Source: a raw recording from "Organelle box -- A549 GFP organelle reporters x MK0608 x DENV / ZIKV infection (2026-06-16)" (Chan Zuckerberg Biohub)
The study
Live human lung adenocarcinoma cells (A549), each well carrying one GFP organelle marker and one mCherry virus reporter, are imaged with or without dengue or Zika virus, and with MK-0608, an inhibitor of viral genome replication, or its solvent DMSO.

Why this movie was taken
It is one of 16 fields of Zika virus plus 30 µM MK-0608 with this marker; uninfected and DMSO wells serve for comparison. Nobody chose it for what it shows. Top left: GFP-TOMM20 (mitochondrial outer membrane), a maximum projection that may not span the whole cell depth. Top right: label-free phase, one plane. Bottom left: mCherry pAL17, a Zika translocation sensor; from general knowledge, such sensors sit in the endoplasmic reticulum and move into the nucleus when cut by the viral protease. Bottom right: merge, GFP green, mCherry magenta. Four frames, 0, 6, 12 and 18 h after the first; filming began a few hours after virus was added (exact delay and dose not given). 0.353 µm per pixel. Spinning-disk confocal; gamma 0.7, brightest parts can saturate; no bleaching, drift or focus correction. Cells can move, divide or detach unseen between frames.

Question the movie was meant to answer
In cells given Zika virus and MK-0608, do the sensor's location and the mitochondria change over 18 h, and if so, how and in which cells?

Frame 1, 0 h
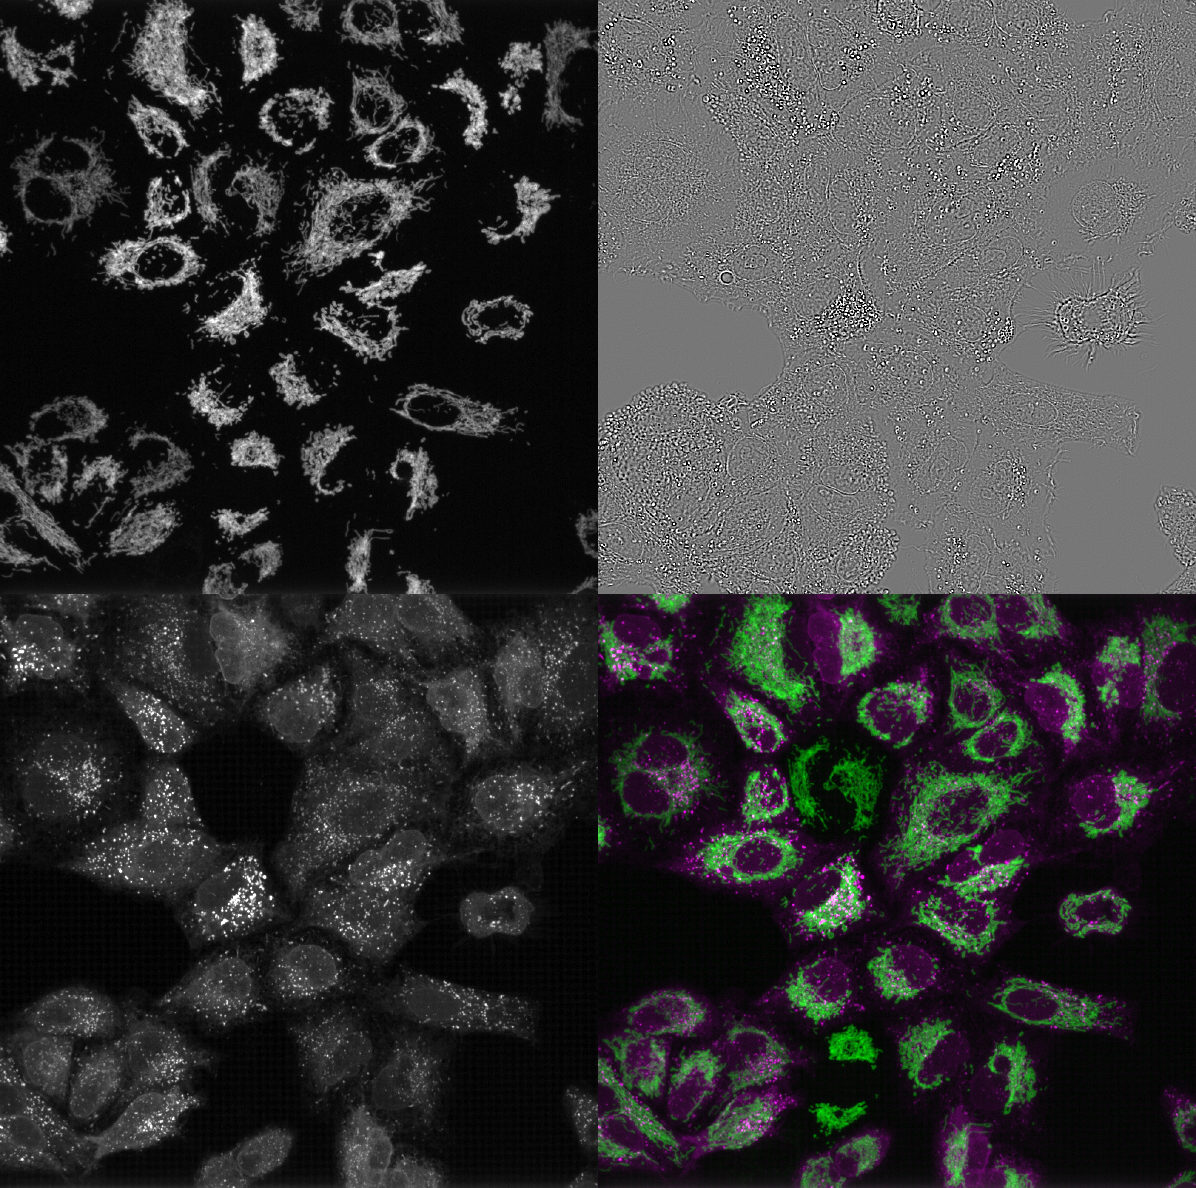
These A549 lung cells have been given Zika virus along with MK-0608. Normally, the incoming plus-strand genome is translated at the endoplasmic reticulum (ER), and the viral NS2B-NS3 protease cuts the polyprotein before NS5 polymerase copies the RNA. MK-0608 is an adenosine analogue known to stop that copying; in Vero cells Zika RNA synthesis starts only about 10 to 12 h after infection, and that is the step it blocks [PMC4862633]. Entry and first-round translation should still be possible, but too little protease should build up to cut much ER-tethered pAL17 and release mCherry into nuclei. GFP-TOMM20 tests whether mitochondria, which flaviviruses can remodel, keep their shape.

At this point the cells look largely healthy. Their mitochondria form filaments and dense networks around the nucleus, often as a crescent on one side. Sensor levels vary, and a few cells with clear mitochondria have almost none, so they cannot report infection. Most others hold diffuse cytoplasmic sensor plus bright puncta, probably lysosomes or aggregates, since mCherry resists degradation. Many nuclei carry a faint signal, but uninfected cells show the same at this time, so it is best read as baseline rather than cleavage. In the large central cell the nucleus is darker than the cytoplasm, and no nucleus stands out as strongly filled. One isolated cell is probably dividing: it has a narrowed waist, mitochondria pushed to its margin around an organelle-poor centre, and retraction fibres that hold it to the dish, though chromosomes are not labelled.

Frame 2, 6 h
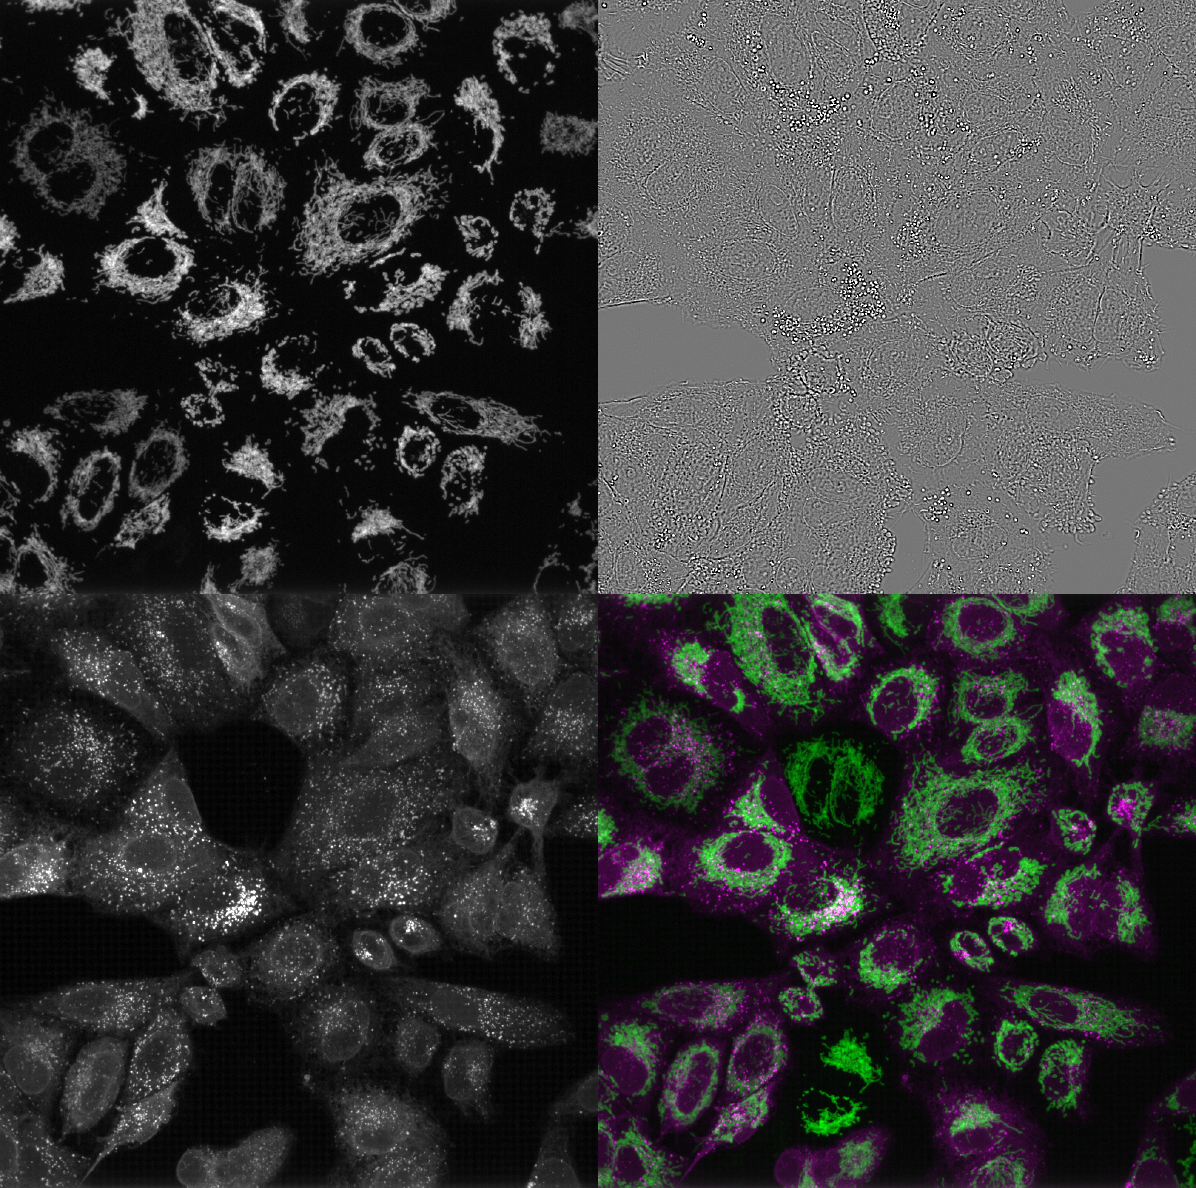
Between 0 and 6 h the cells kept cycling, with no sign of a spreading infection response. Several small, compact cells now sit in closely matched pairs where single larger cells were before, most clearly below the large central cell. They are probably recent daughters. Their mitochondria form tight rings around small nuclei, as expected before a daughter fully respreads, so this compaction need not mean viral damage. Some daughters also carry pAL17 puncta clustered beside the nucleus, probably inherited lysosomes or aggregates crowded into less cytoplasm.

The isolated, waisted cell has been replaced by two spread cells that meet along a seam, each with its own nucleus and mitochondria. This is the outcome expected if it was finishing division, and it argues against death.

Elsewhere mitochondria remain filamentous, and no nucleus has clearly filled with mCherry; in the large central cell the nucleus stays at about 0.7 of the cytoplasmic level. This does not yet show that MK-0608 is working, because an infected field without the drug also has no strongly filled nucleus at this time. Infection is probably still too early for enough protease to accumulate. Sensor-negative cells remain uninformative.

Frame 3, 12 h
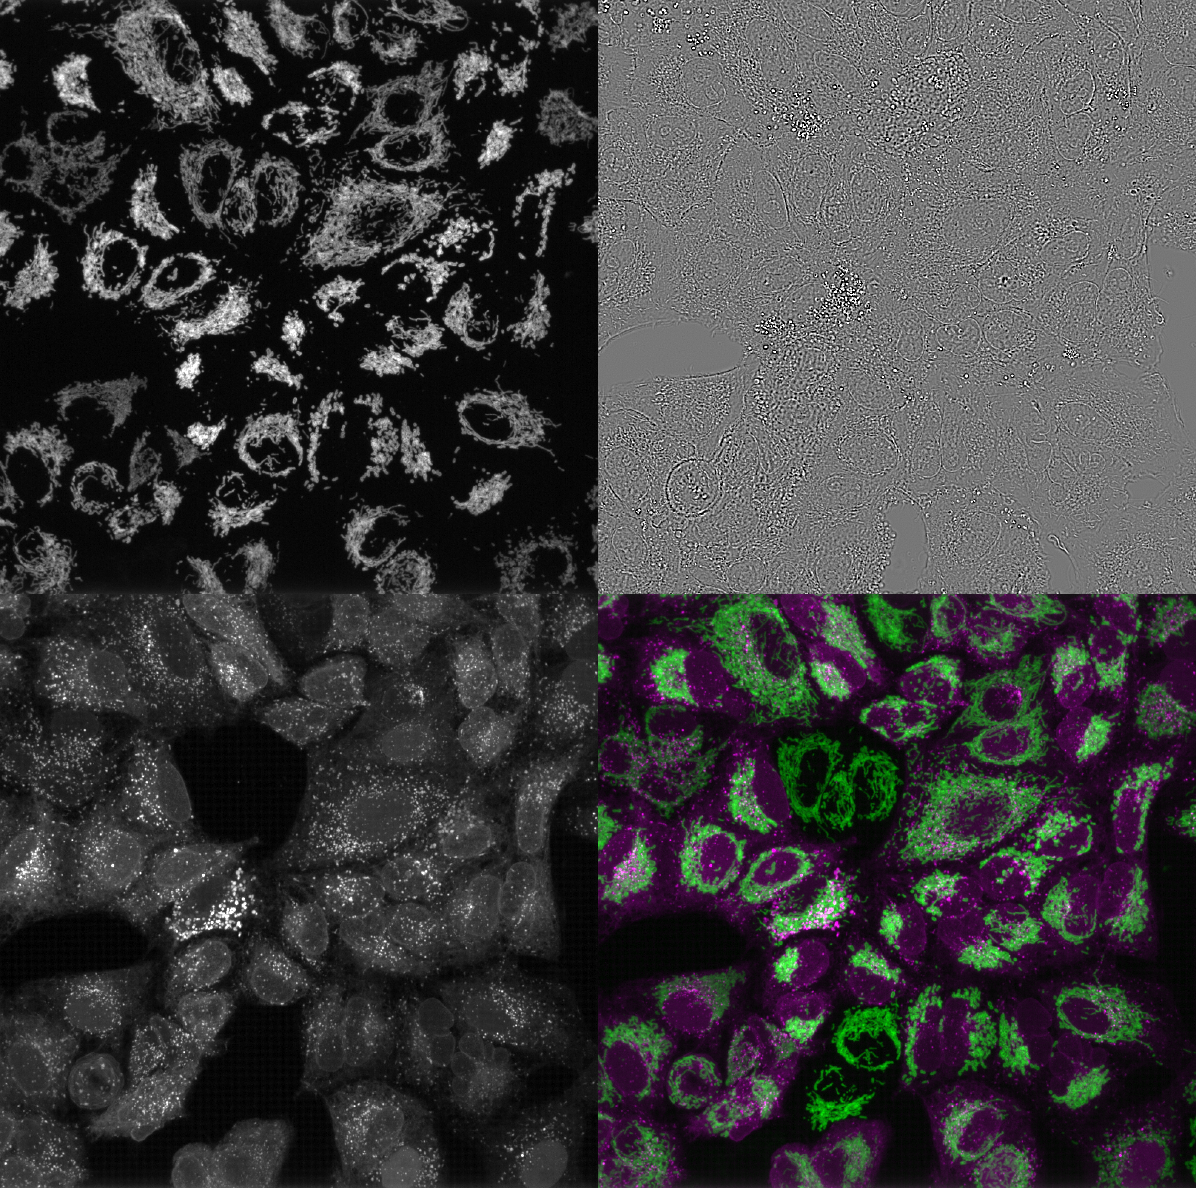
The population is still dividing and respreading rather than deteriorating. The small paired cells below the large central cell have broadened and joined the sheet, which supports reading them as daughters. Below and to the left of the central sensor-negative cells, two mitochondrial rings now sit side by side where one larger ring was, probably another division. At the lower left, a cell has rounded with a sharp phase edge, mitochondria at its margin and a sensor-poor centre, probably mitosis, though early detachment is possible.

pAL17 has begun to shift toward the nucleus in some cells. The large central nucleus rose from about 0.7 of the cytoplasmic level to equal it, the new pair rose similarly, and a smooth nucleus near the lower edge reaches about 1.7 times its surroundings. A puncta-rich cell beside the pair did not rise, so focus alone is an unlikely cause. Limited cleavage is probable in these cells, but across the field the number of faint discs hardly exceeds that in uninfected wells. No nucleus is strongly filled, whereas many already are in an infected field without the drug. That fits MK-0608 holding back replication and hence protease.

Most mitochondria remain filamentous. A few cells, and parts of the large central cell, hold shorter rods, which suggests local fission. Since the field as a whole has hardly changed, these rods cannot be tied to virus.

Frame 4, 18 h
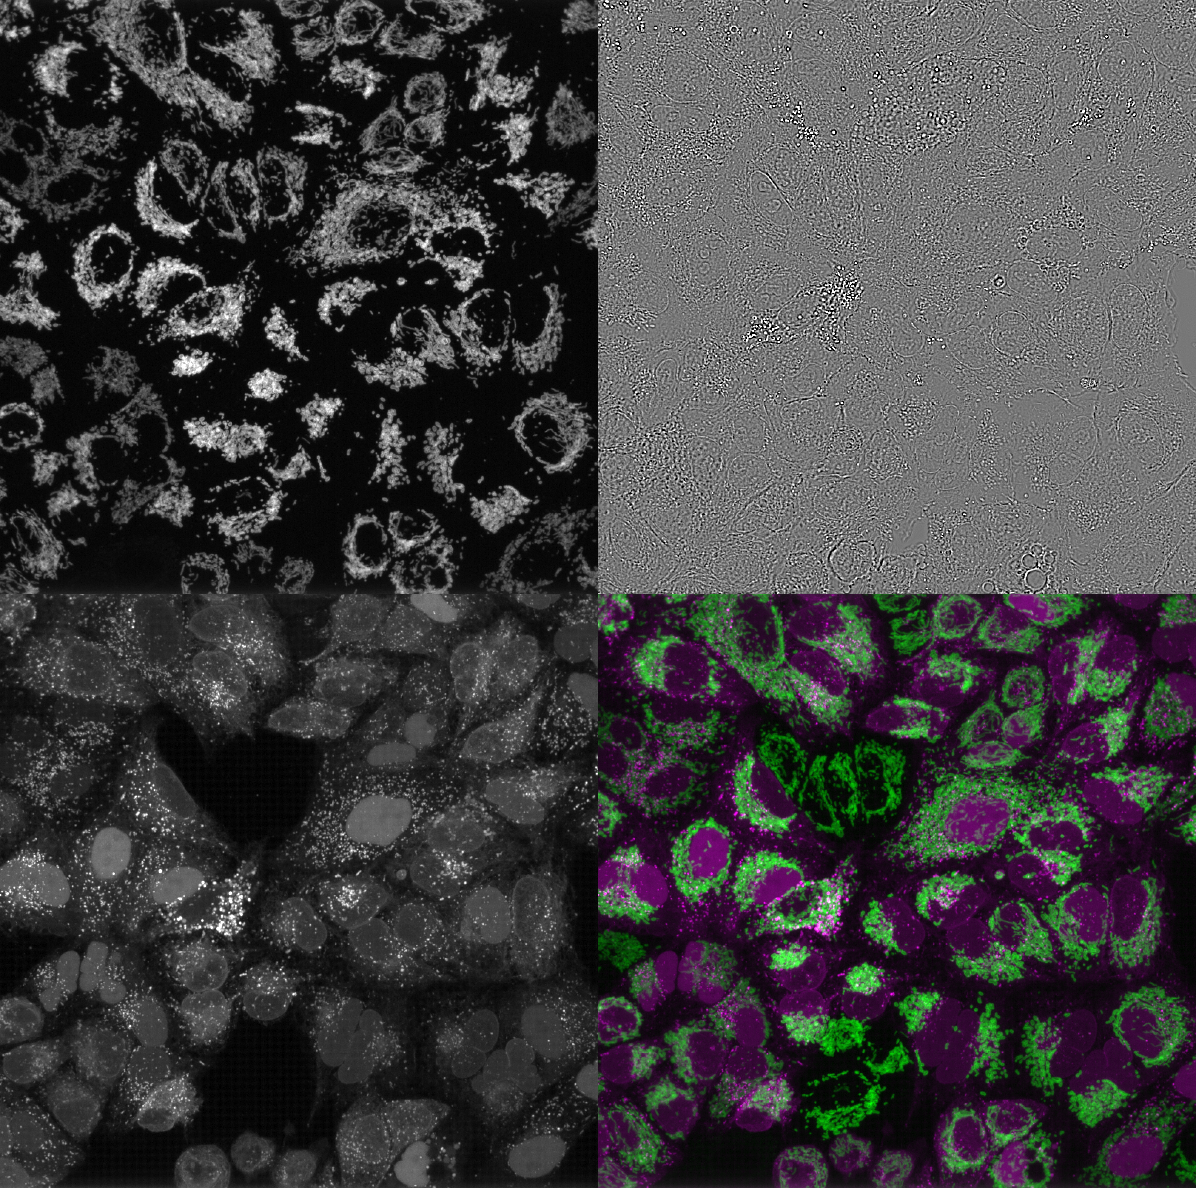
Between 12 and 18 h a scattered subset of cells moved pAL17's mCherry into the nucleus, probably because viral protease cut the sensor. The large central nucleus rose from level with its cytoplasm to about three times it, and both cells of the pair to its left to more than twice. About six nuclei are now bright and evenly filled, and roughly ten more moderately so. The puncta-rich cell beside the pair stays near parity, which argues against a field-wide focus or leak effect. Uninfected cells given the drug show no such filling by this time, but an infected field without it was widely filled six hours earlier. MK-0608 therefore seems to delay and limit replication, with breakthrough in some cells, rather than abolish it.

Mitochondria have shortened modestly in many cells, into rods, beads and small rings. The large central cell shows this, but so do cells without bright nuclei, while the filled pair keeps dense networks and the sensor-negative cells keep longer filaments. Fission thus does not track cleavage cell by cell. Uninfected drug-treated wells did not shorten, so drug or imaging alone is a poor explanation.

Near the lower edge, one cell with a filled nucleus now holds vacuoles up to about 7 µm wide that push mitochondria aside. Zika causes ER-derived vacuoles in other cells [PMC6971992], but similar vacuoles occur in an uninfected drug-treated cell, so these need not be viral. Elsewhere, cells have closed the left-hand gap, and spread cells lie where the rounded one was, which favours completed mitosis over detachment.

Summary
Zika RNA is translated at the ER, where the viral protease can cut pAL17 and free mCherry to enter the nucleus; a related ER-tethered reporter works this way with the Zika protease [PMC9640912]. MK-0608 should limit this by blocking genome copying. From 0 to 6 h, A549 cells kept filamentous perinuclear mitochondria and no nucleus filled. A waisted cell at 0 h had become two by 6 h, and compact pairs at 6 h broadened by 12 h, so the population kept dividing and respreading. By 12 h nuclear sensor had begun to rise in some cells, including the large central one. By 18 h about six nuclei were brightly filled and roughly ten more moderately, beside dimmer neighbours, so the sensor was probably cut in those cells. Over the same interval many mitochondria shortened modestly, including in cells without bright nuclei. The central sensor-negative cells kept longer filaments. Cells also closed the left-hand gap, so the sheet was growing rather than collapsing, although one cell with a filled nucleus became vacuolated.

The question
The sensor did relocate, clearly only at 18 h. In the large central cell the nucleus-to-cytoplasm ratio went from about 0.7 at 6 h to 1 at 12 h and 3 at 18 h; other cells stayed near parity. A second field of this well also filled at 18 h. Two uninfected drug-treated fields and one uninfected DMSO field showed almost no filling, whereas one infected DMSO field was widely filled by 12 h. MK-0608 therefore appears to delay and reduce cleavage by roughly six hours or more, without abolishing it. That rests on few fields and one well per condition. Mitochondria also changed, mostly between 12 and 18 h, but shortening did not match nuclear filling cell by cell. Uninfected fields did not shorten and the infected DMSO field did slightly, yet the second field of this well filled without shortening, so a link to infection is unsettled. Sensor-negative cells cannot report infection, and six-hour gaps hide the onset.

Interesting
1. Two neighbouring cells left of centre, probably daughters of one cell seen at 6 h, both have filled nuclei at 18 h. Their nuclei rose together, from level with the cytoplasm at 12 h to more than twice it. Infection may have been inherited through division, or both daughters infected separately. Confidence is moderate for sisterhood and low for inheritance. Frequent imaging with lineage tracking, compared with unrelated neighbours, would test it.

2. The cell near the lower edge that holds large vacuoles at 18 h already had a fairly bright nucleus at 12 h. Vacuolation may follow advanced infection, as with Zika in other cells [PMC6971992]. However, an uninfected drug-treated cell held similar vacuoles from 6 h on with no nuclear filling, so stress or drug could also produce them. ER and endolysosomal markers, viral protein staining and vacuole counts across drug-only and DMSO wells would separate these.

3. The central sensor-negative patch grew from about two cells to four while staying dark, suggesting a clone that lost, silenced or never carried pAL17. Confidence is moderate. Sorting these cells and measuring reporter DNA and RNA would distinguish absence from silencing; staining for viral RNA would show whether they are infected.

